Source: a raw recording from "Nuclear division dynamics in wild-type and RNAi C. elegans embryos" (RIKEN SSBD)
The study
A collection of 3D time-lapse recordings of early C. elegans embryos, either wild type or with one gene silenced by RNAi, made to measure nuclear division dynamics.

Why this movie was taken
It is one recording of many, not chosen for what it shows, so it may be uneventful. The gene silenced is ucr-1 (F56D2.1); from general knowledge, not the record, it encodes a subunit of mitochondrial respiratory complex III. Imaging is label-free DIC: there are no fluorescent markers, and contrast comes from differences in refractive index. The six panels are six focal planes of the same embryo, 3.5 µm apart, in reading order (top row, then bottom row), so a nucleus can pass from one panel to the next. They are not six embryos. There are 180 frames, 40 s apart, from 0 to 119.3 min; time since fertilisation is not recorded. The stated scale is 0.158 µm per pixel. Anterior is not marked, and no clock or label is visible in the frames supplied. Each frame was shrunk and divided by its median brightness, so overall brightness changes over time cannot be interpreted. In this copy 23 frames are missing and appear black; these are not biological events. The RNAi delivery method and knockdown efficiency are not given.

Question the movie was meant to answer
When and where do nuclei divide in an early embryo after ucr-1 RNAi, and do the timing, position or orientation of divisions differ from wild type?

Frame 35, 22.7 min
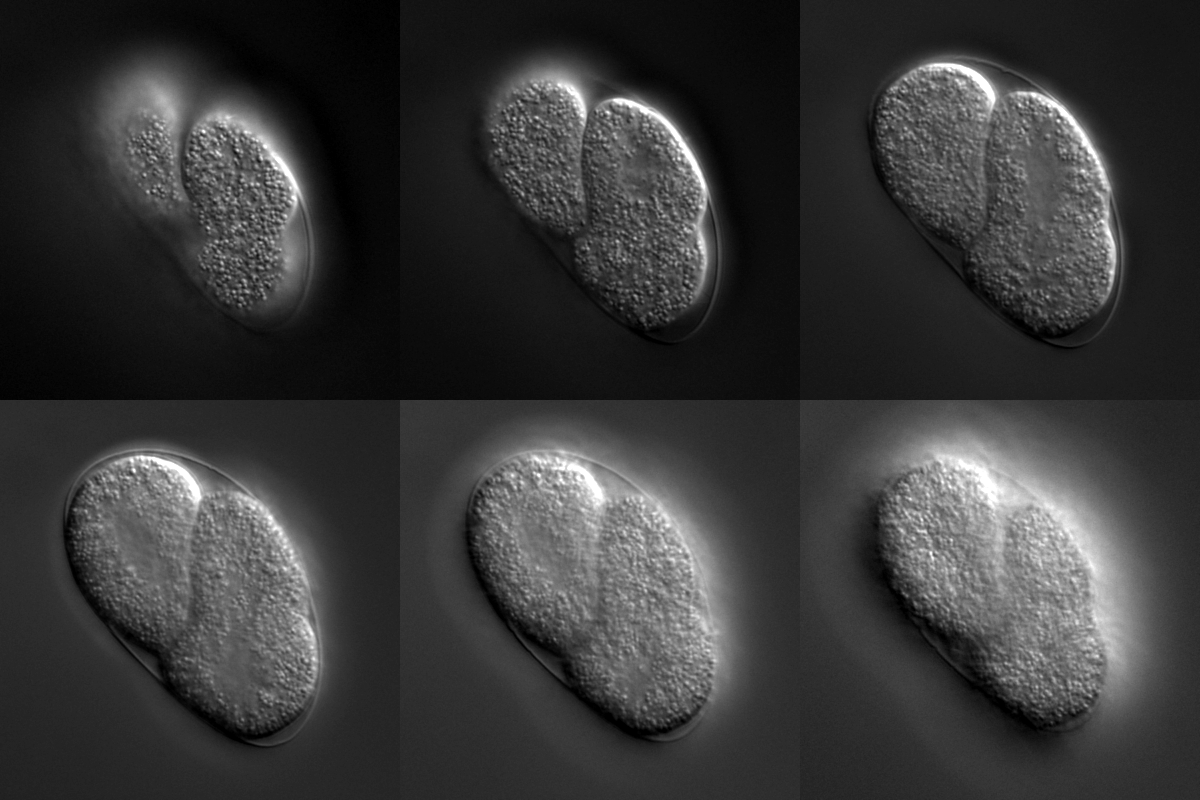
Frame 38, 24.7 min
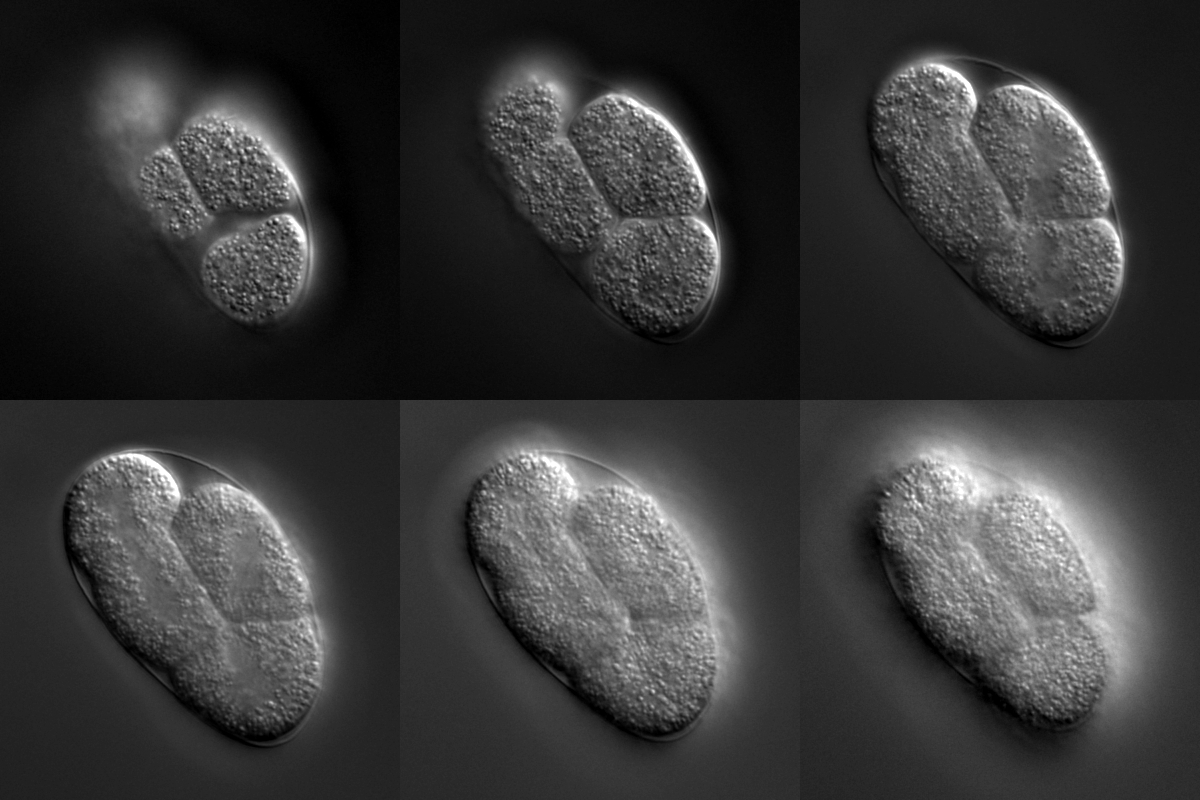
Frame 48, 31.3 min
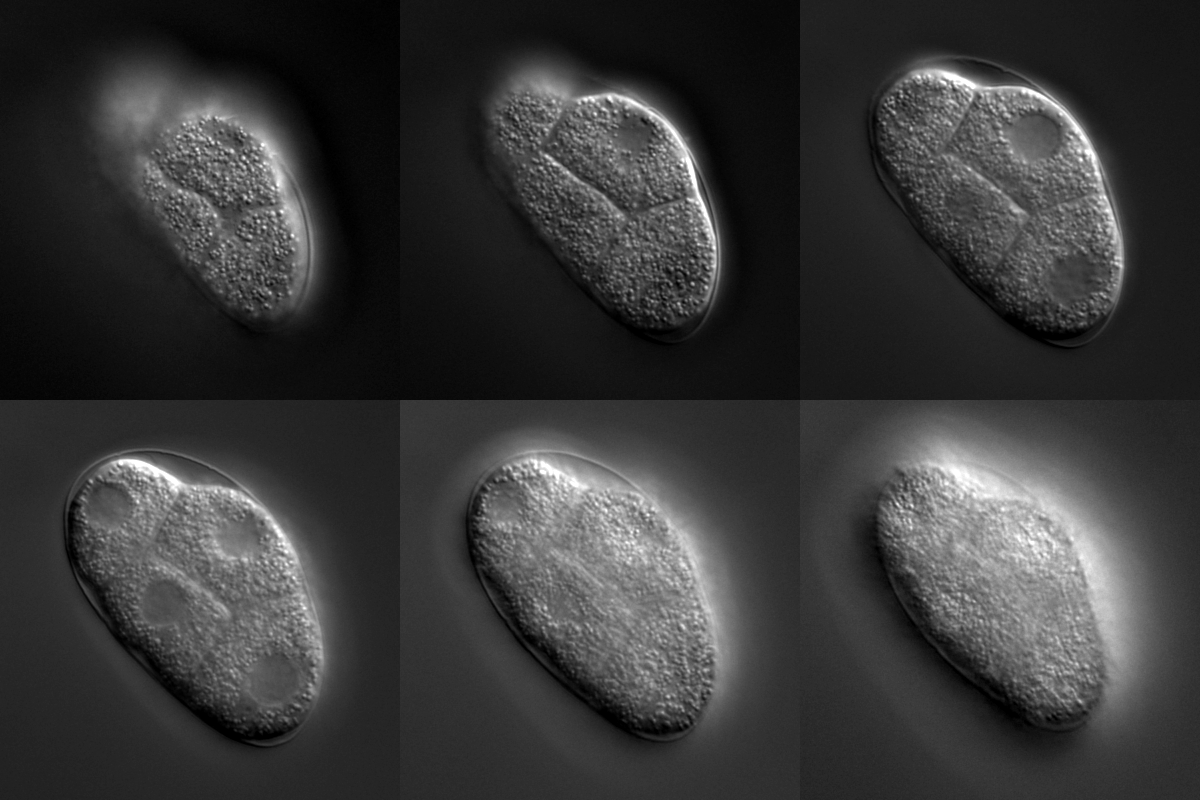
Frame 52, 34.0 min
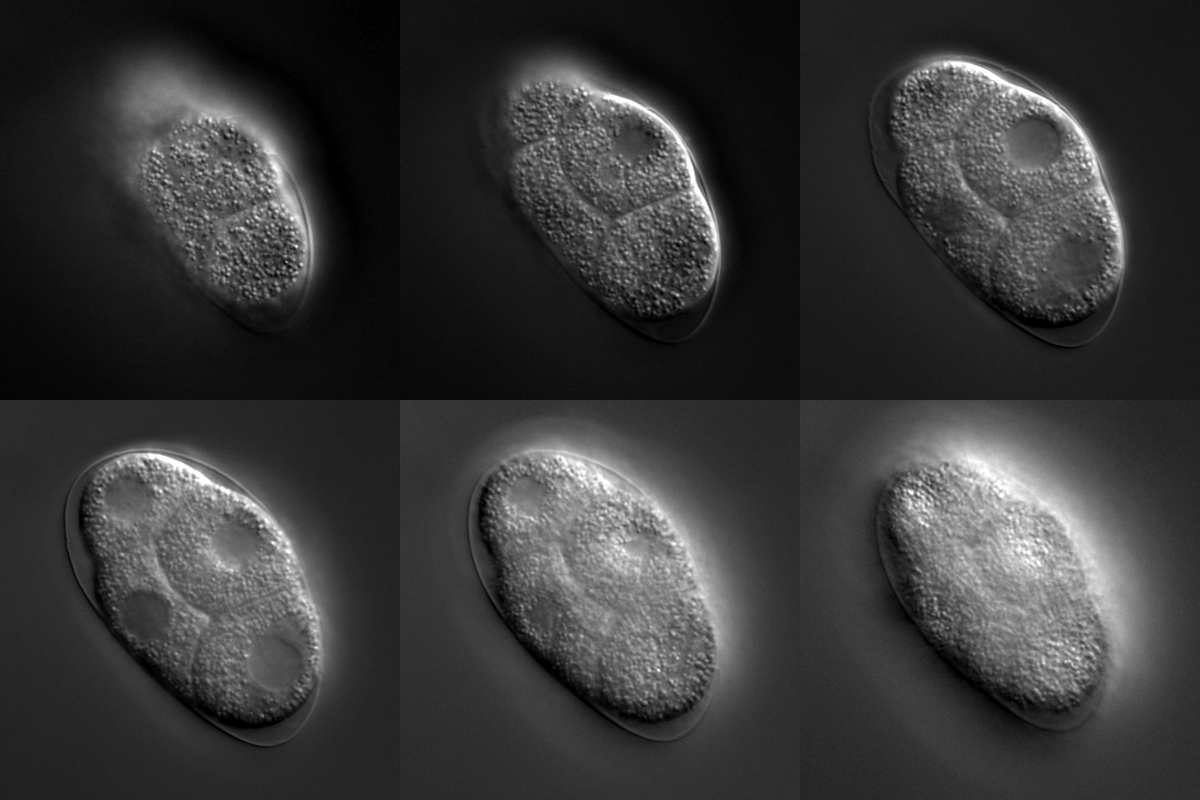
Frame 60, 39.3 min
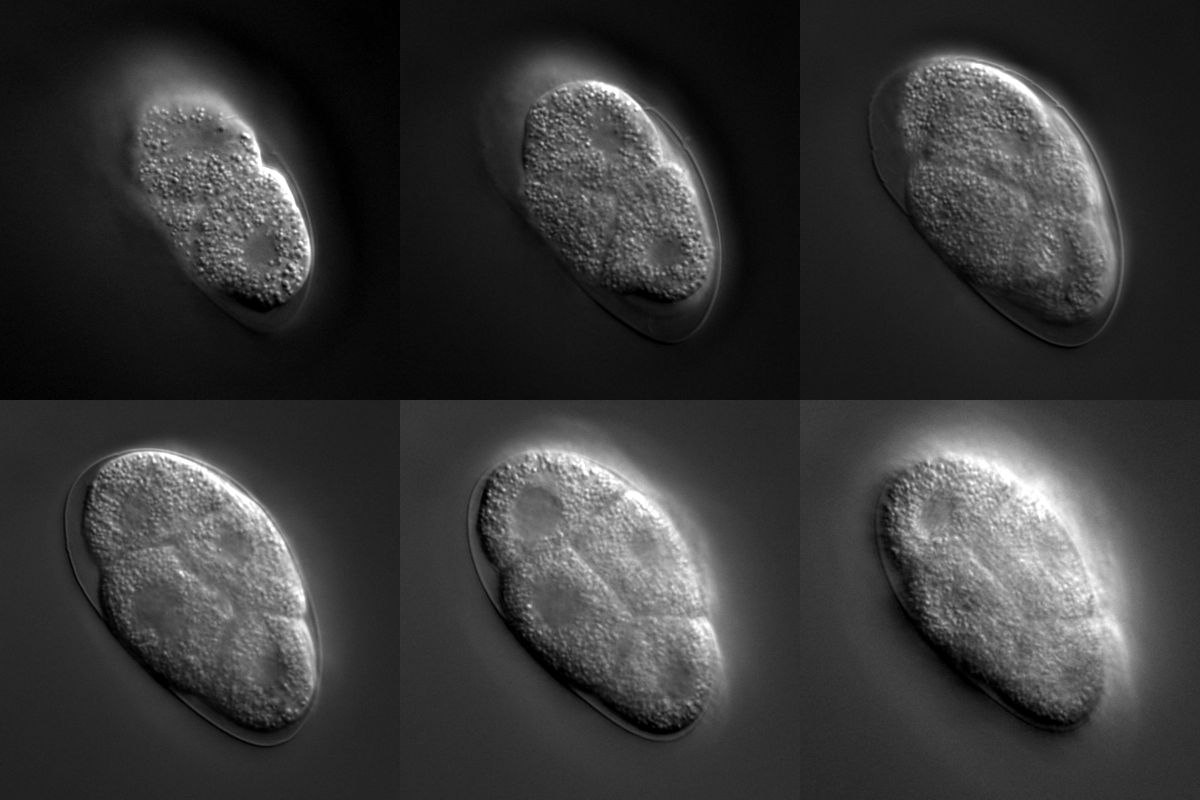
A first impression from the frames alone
AB clock runs slower than in controls while keeping normal order and near-synchrony. AB furrows at 22.7 min and its descendants make their fourth round of cleavages at about 76.6 min, an interval near 54 min. The summary gives 52-53 min for a second ucr-1 RNAi embryo and 44-47 min for four wild types; those recordings are not visible here. Weaker respiration could plausibly lengthen each cycle without blocking any step, and so could a cooler stage. Two RNAi embryos and an unknown temperature leave the cause open.

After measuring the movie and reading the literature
Two ucr-1 RNAi embryos divide about 15% slower
Two of two worm embryos treated to silence a mitochondrial gene took about 13-17% longer over their early AB divisions than four of four untreated embryos, but no untreated embryo carried the same date code and no temperature was recorded, so a microscope stage 1.4-2 °C cooler would explain it as well.

The test that would decide the cause, an untreated or vector embryo from the same session with logged temperature, cannot be run on these files. What follows is a measured difference in tempo, not a demonstrated effect of the gene.

The early worm embryo divides in rhythmic waves: AB and its descendants cleave almost together, while the P1 side follows a little later. The first reader proposed that this rhythm is slower after ucr-1 RNAi, without disorder.

The slowing is there in 2 of 2 RNAi embryos and 0 of 4 wild types. Image change between frames pulses at the AB waves, and furrows were checked by eye. From AB cleavage to the fourth AB round takes 54.0 and 52.0 min, against 44.3-47.0 in wild type; to the next round, 82.7 and 80.0 against 69.0-72.3. Stretching whole traces onto one another gives 1.13-1.20 for RNAi against wild type and 0.96-1.04 among wild types, though the second RNAi embryo aligns less well. The AB cycle itself is already long (15.0 and 15.3 against 13.0-14.0 min). These are raw focal planes, and missing frames cannot shift an event enough to create the gap; the stated frame interval is taken on trust.

'Normal order and near-synchrony' is less secure. AB divides before P1 in 6 of 6 movies, and the fourth AB pulse is no broader than in wild type, but later order and the ABa/ABp round were not scored. Some measurements go against a uniform slowdown: a single factor fits the main embryo but fails the second (chi2 23.9, resting largely on a round lost in missing frames), and the short P1 lag and one unassigned pulse interval do not look stretched, at 40 s resolution.

The cause does not follow. Both RNAi embryos share one date code; wild types carry three others. The nominal protocol was 22 °C, but no session temperature is recorded. With a published Q10 near 2.8, 1.4 °C of cooling gives 15%. Three wild-type sessions agree within 4%, which favours the gene; a 1.2-fold range among 52 embryos filmed consistently favours ordinary variation. I judge knockdown 45%, temperature 43%, variation 10%, artefact 2%.

The nearest paper opened on tempo is PMC10070942; for cause, PMC2265476 describes a mitochondrial-function phenotype class without, in the passages read, naming this gene. I could not open the database paper. What remains new is two timings for ucr-1 RNAi. Filming ucr-1 and vector embryos side by side, with a second complex III knockdown, would settle it.

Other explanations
(b) Cooler stage or room in the 040803 session, about 43%. For: no WT shares the RNAi date code; interval ratios averaged over both embryos are 1.12, 1.19, 1.13, 1.13; about 1.4 °C at Q10 2.8 (about 2 °C at Q10 2.0) gives 15% (Q10 from PMC12394406). Against: nominal protocol 22 °C; three WT sessions differ by under 4%; one scaling factor fits main (p 0.13) but not movie 01 (chi2 23.9). That failure rests largely on the AB4 round, which falls in missing frames, so it is weak evidence either way.
(c) Ordinary embryo or session variation, about 10%. For: 52 embryos in PMC10070942 span a 1.2-fold range of rates though imaging conditions were consistent, so 13-17% lies inside a published spread. Against: both embryos lie on the same side, beyond a WT spread here of about 5%. Welch p 0.03 treats siblings or same-session embryos as independent; the session-level test (p 0.02) has one RNAi session and 2 df. I rely on neither.
(d) Artefact, about 2%. The panels are focal planes, not projections, and dividing by the median brightness cannot move an event in time. Excerpting (missing frames) can shift an event by about 1-2 frames (up to 1.3 min), against gaps of 5.0-9.7 min to any WT on AB-AB8 and 7.7-13.7 on AB-AB16. The numbering keeps the black frames. A wrong stated frame interval could produce the result and cannot be checked.
(e) Size: one-cell 54x33 and 57x30 µm versus WT 52-56 x 32-34; no clear difference, though movie 01 is the narrowest. Mounting not measurable.

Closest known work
Nearest opened: PMC10070942 (passages read): 52 embryos with rates varying 1.2-fold and cell cycle lengths 1.14-1.40-fold; same quantity, similar size of difference, but no mitochondrial knockdown; no F56D2 or ucr-1 passage was returned. Left as new: only two embryo-level timings for ucr-1 RNAi, cause unassigned.
PMC2265476 (passages read): reanalysis of an RNAi early-embryo screen with a 'mitochondrial function' class and defect signature; the passages do not list its defects or F56D2.1. Nearest for the proposed cause.
PMC1175842 (passages read): same group, 4D DIC, 40 s for 2 h at 22 °C; gives the nominal temperature, not that of these sessions.
PMC12394406 (passages read): early embryonic cycles, including C. elegans data, scale with temperature, Q10 about 2.8; supplies the rival, not RNAi.
PMC1343549 (abstract only): anoxia reversibly arrests blastomere cycles; arrest rather than slowing.
Large RNAi screens scoring slow pace for mitochondrial genes are recalled only; searches did not return them.

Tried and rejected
A heavier texture script did not complete and was redone at lower resolution. The ABa/ABp round was not used because frames 58-59 are missing in main. Uniform scaling as a way to separate temperature from knockdown: fits main (p 0.13), fails movie 01 (chi2 23.9), and knockdown could also scale uniformly, so rejected as a discriminator. EMS/P2 timing was inspected but not scored because cells leave focus.

